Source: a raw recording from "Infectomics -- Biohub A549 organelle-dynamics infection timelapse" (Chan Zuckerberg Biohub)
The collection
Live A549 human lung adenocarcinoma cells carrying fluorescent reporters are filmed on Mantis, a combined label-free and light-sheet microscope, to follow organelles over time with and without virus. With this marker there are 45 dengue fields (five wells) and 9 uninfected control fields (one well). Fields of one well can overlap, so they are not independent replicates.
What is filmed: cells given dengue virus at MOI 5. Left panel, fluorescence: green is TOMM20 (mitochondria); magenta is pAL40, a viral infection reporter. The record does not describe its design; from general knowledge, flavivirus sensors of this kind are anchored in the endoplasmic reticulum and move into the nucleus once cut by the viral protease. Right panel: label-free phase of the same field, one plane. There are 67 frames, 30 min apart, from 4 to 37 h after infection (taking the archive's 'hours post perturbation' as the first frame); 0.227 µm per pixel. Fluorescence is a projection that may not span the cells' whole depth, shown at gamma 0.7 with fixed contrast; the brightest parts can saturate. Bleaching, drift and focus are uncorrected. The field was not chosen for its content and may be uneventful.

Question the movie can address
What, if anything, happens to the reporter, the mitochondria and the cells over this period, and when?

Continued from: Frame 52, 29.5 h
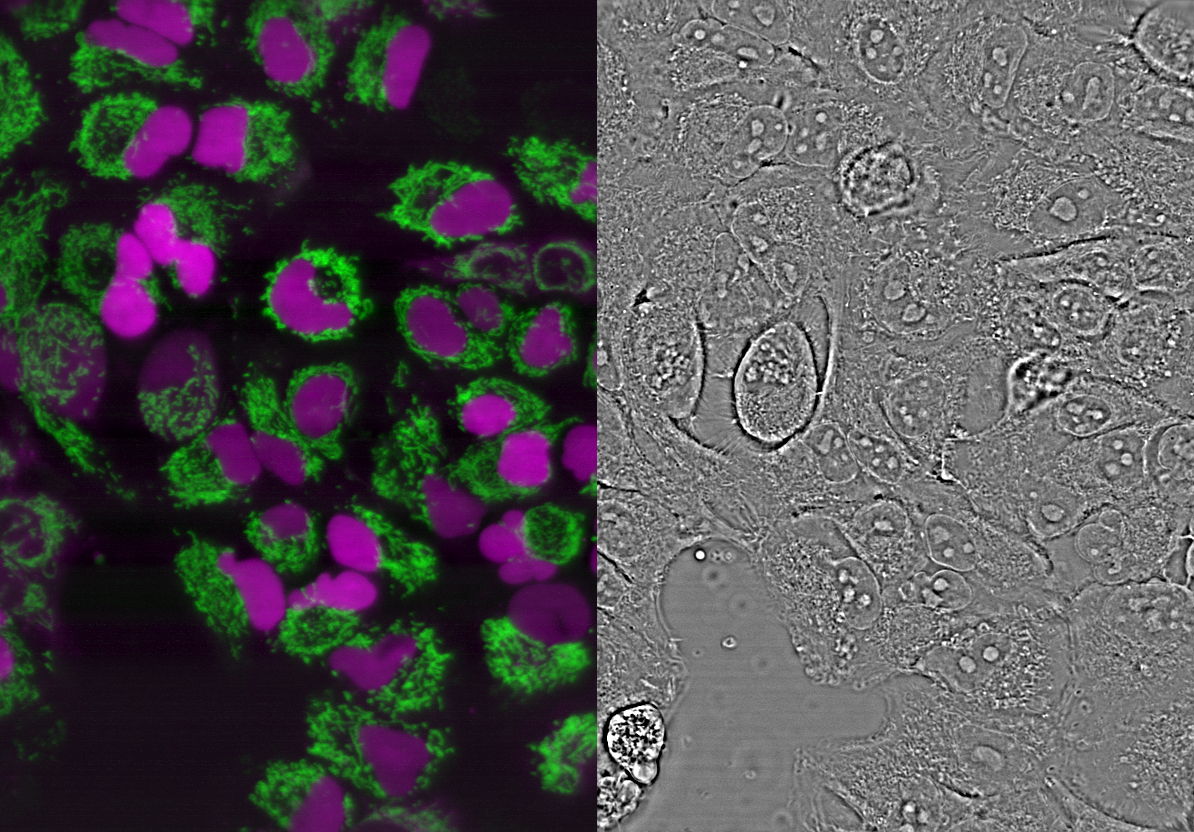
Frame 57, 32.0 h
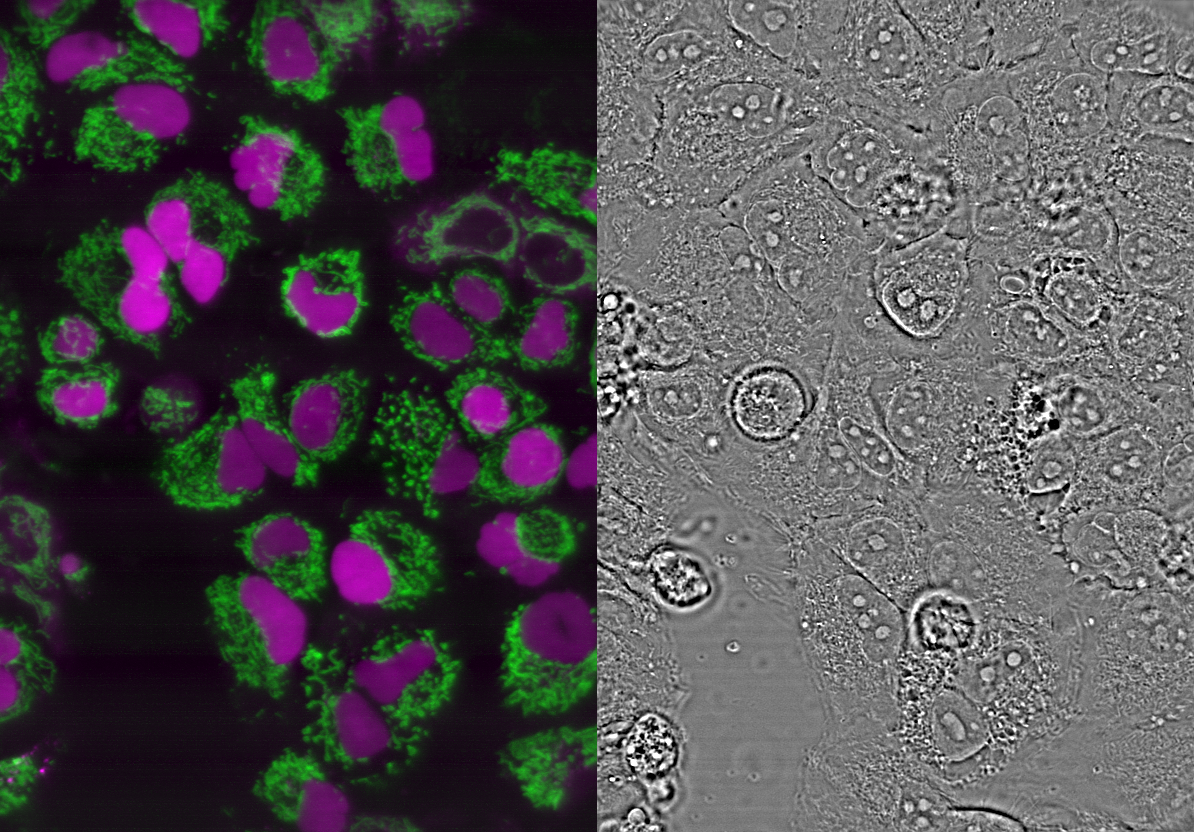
Cell death spreads further. The vacuolated upper-right cell contracts and dims at 30 h, rounds up without fluorescence by 30.5 h, then breaks into debris, so its vacuolation preceded failure. A bright cell near the gap blebs at 30 h with its nucleus still full, but loses pAL40 by 30.5 h and shrivels, resembling the earlier apoptoses. At 32 h a further round, refractile body holding pAL40 in a compact lump lies at the gap's margin, probably another dying reporter-positive cell.

The two retracting cells diverge. One divides, and both daughters regain nuclear reporter, unequally, by 31 h. The other stays rounded with a faint pAL40 haze through 32 h, far longer than earlier mitoses, suggesting mitotic delay or slow death.

Mitochondria now fragment in some undivided cells. In a central-right cell beside older debris, filaments become separated dots as vacuoles accumulate, and a lower cell changes similarly. Dengue protease can do this in principle: in A549 cells it cleaves the mitofusins that drive fusion, and expressing the active protease leaves mitochondria short (PMC4696832). Early death could look the same, and many neighbours keep networks. The reporter-excluding daughters expand with dark nuclei and filamentous mitochondria.

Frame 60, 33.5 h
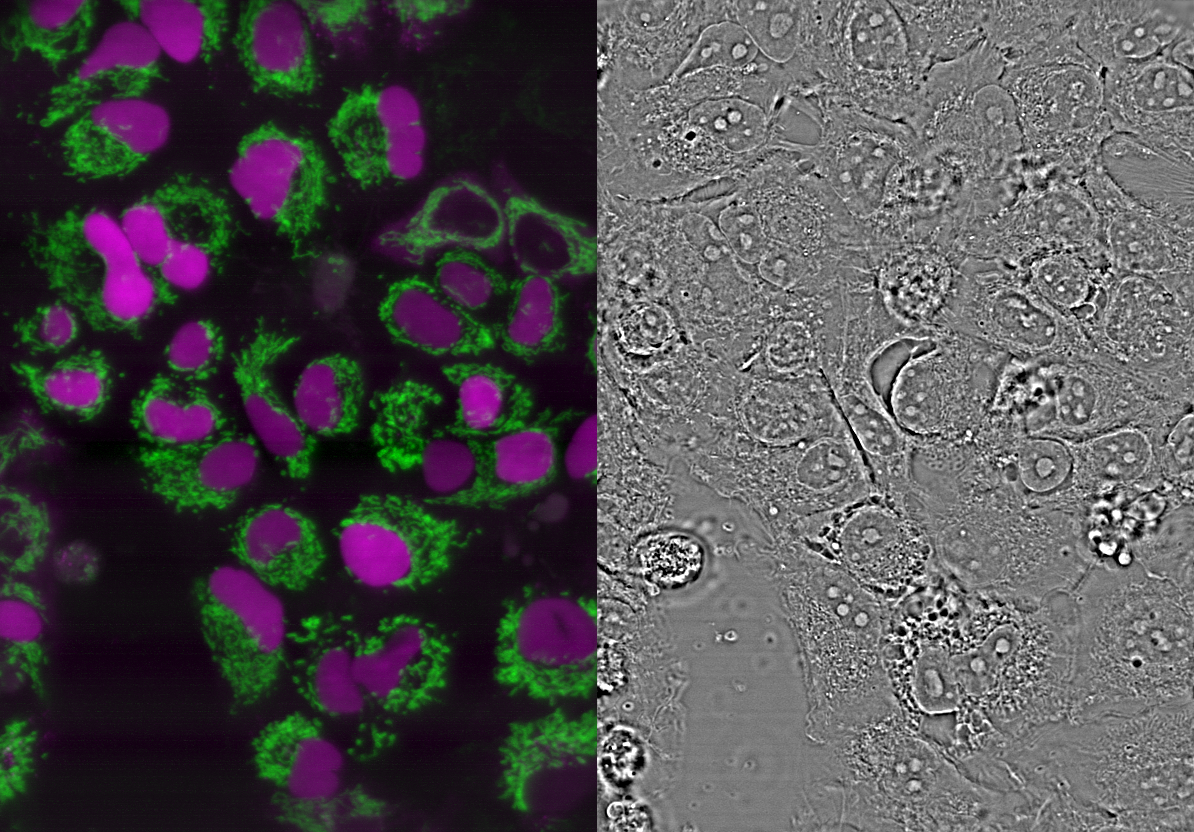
Two more reporter-positive cells die, while the long-rounded left-hand cell turns out to have been in mitosis. That cell divides by 32.5 h, and by 33 h its small and larger daughters hold pAL40-filled nuclei. This settles the question at 32 h as probable mitotic delay rather than slow death, although the larger daughter's nucleus is lobed and the split looks unequal.

The deaths differ. A right-hand cell whose nucleus wrapped around its mitochondria becomes blebs containing round pAL40 lumps by 32.5 h, then fades, as in the earlier apoptoses. A horseshoe-nucleus cell, probably the central one, was contracted at 32 h. By 32.5 h it rounds without large blebs, its reporter is mostly lost and its TOMM20 lies in round dots, suggesting mitochondrial fragmentation with early membrane leakage, perhaps lytic death.

The fragmented central-right cell survives, its mitochondria gathering into a denser cluster, so fragmentation is not immediately fatal. A cell below becomes granular at its rim but keeps its nucleus and network. The reporter-excluding daughters remain dark and filamentous.

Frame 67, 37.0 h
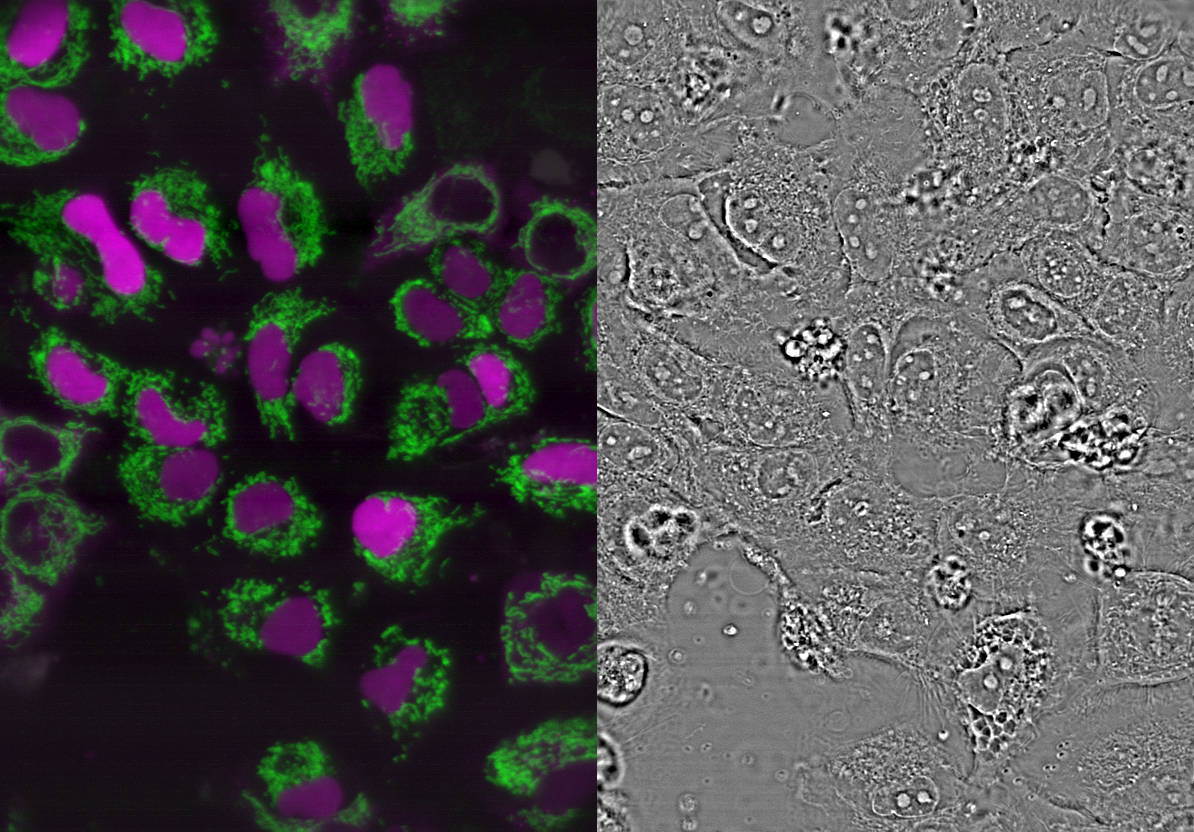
Cell loss is now the main process, and it remains asynchronous. An upper-left cell becomes a bleb cluster by 34 h. The cell along the free edge loses its nuclear pAL40 at 34 h, rounds with TOMM20 in dots, then shrivels into a tethered remnant. A cell near the top of the island and one at its right both collapse into blebs at 35.5 h. A small central cell, intact at 36 h, blebs at 36.5 h and is petal-like pAL40 lumps by 37 h, probably by apoptosis. It is the smaller daughter of the delayed mitosis, dead about 4 h after birth, so that faulty or prolonged division may have contributed. The lower cell fills with vacuoles around sparse mitochondria but keeps its nucleus, perhaps from ER swelling or endolysosomal stress.

The nucleus whose lobes looked nearly separate at 26.5 h broadens into one bean shape, so its lobes were probably always connected. The fragmented central-right cell survives, its mitochondria ringing a pocket beside its nucleus.

Both reporter-excluding pairs, in the island and across the gap, stay alive and filamentous. These five deaths struck reporter-positive cells, yet many equally bright ones live. The two uninfected fields examined lose very few cells over the same hours, so dengue is the probable cause, though nothing here shows the mechanism.

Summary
A549 cells make mitochondria-rich networks, divide and spread while dengue, if it has established infection, translates and copies its RNA on ER membranes. At 4 h most nuclei exclude pAL40 and TOMM20 outlines tubular mitochondria. Between 7 and 8 h the two edge nuclei begin to fill without dividing, roughly doubling or more again by 11 h, and by 18 h most nuclei are positive, at unequal levels. Frequent divisions up to 19.5 h release reporter at envelope breakdown, and daughters recapture it, usually within an hour; brighter mothers tend to give brighter daughters. Nuclei of many positive cells become lobed or curl around a perinuclear pocket. Mitosis then pauses until about 27 h. One cell dies at 21.5 h, probably by apoptosis, and losses accelerate from 27 h to 37 h to at least a dozen, some by blebbing and some by rounding with reporter loss. Late on, mitochondria fragment and vacuoles accumulate in some cells, while many neighbours keep networks. Two reporter-excluding cells divide, by 28 and 29 h, into dark, filamentous daughters that survive.

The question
The movie answers much of this. pAL40 enters nuclei from about 8 h and is widespread by 18 h (compare 4, 11 and 18 h). Reporter-bright nuclear area rises from under 2% of the field at 8 h to about 15% at 18 to 26 h. It also rises in the two infected fields measured from other wells, but falls from the start in three uninfected fields. In the uninfected fields viewed, nuclei stay dark even after cells divide. With entry in undivided cells, as at 12.5 h, and onset like that of a published dengue protease reporter (about 8 h, PMC9640912), viral cleavage is the best explanation; mitosis only redistributes what has been freed. Mitochondria show no general collapse; distinct fragmentation appears in some cells around 32 h. Deaths begin at 21.5 h and cluster after 27 h, mostly in reporter-positive cells, whereas uninfected fields lose very few, so infection is the probable cause. Many bright cells survive at 37 h, so reporter entry does not predict death. The controls share one well, and no viral protein was stained, so the causes of nuclear, mitochondrial and death changes in any one cell remain inferred.

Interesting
1. Positive nuclei indent around a mitochondria-poor pocket, and two rotate with it (18 to 26.5 h). Most nuclei in the uninfected fields viewed stay oval. The pocket may hold virus-remodelled ER, which bends nuclei into bean shapes in Zika-infected cells by 24 h but matured only by 48 h with dengue (PMC8699624), or the centrosome and Golgi. The shape change is clear, its cause uncertain. Staining NS3 or dsRNA, Golgi and centrosome, with shape measured against uninfected cells, would separate these.

2. Two reporter-excluding lineages divide without loading their nuclei and keep long mitochondrial filaments, whereas many positive cells have shorter, clustered ones at 37 h. They may be uninfected, resistant or simply low in reporter. Dengue protease cleaves mitofusins in A549 cells (PMC4696832), which could explain the contrast, but the link rests on two lineages. End-point staining for viral RNA and total reporter, with filament length measured per cell, would test it.

3. Divisions pause between about 19.5 and 27 h and resume first in reporter-excluding cells; one positive cell then stays rounded for roughly 2.5 to 3 h, and its smaller daughter dies about 4 h after birth. The uninfected fields still show a few divisions during those hours. Viral cell-cycle interference, crowding or partial synchrony could explain this; confidence is low with so few events. FUCCI and a chromosome marker, with and without a replication inhibitor, would help.

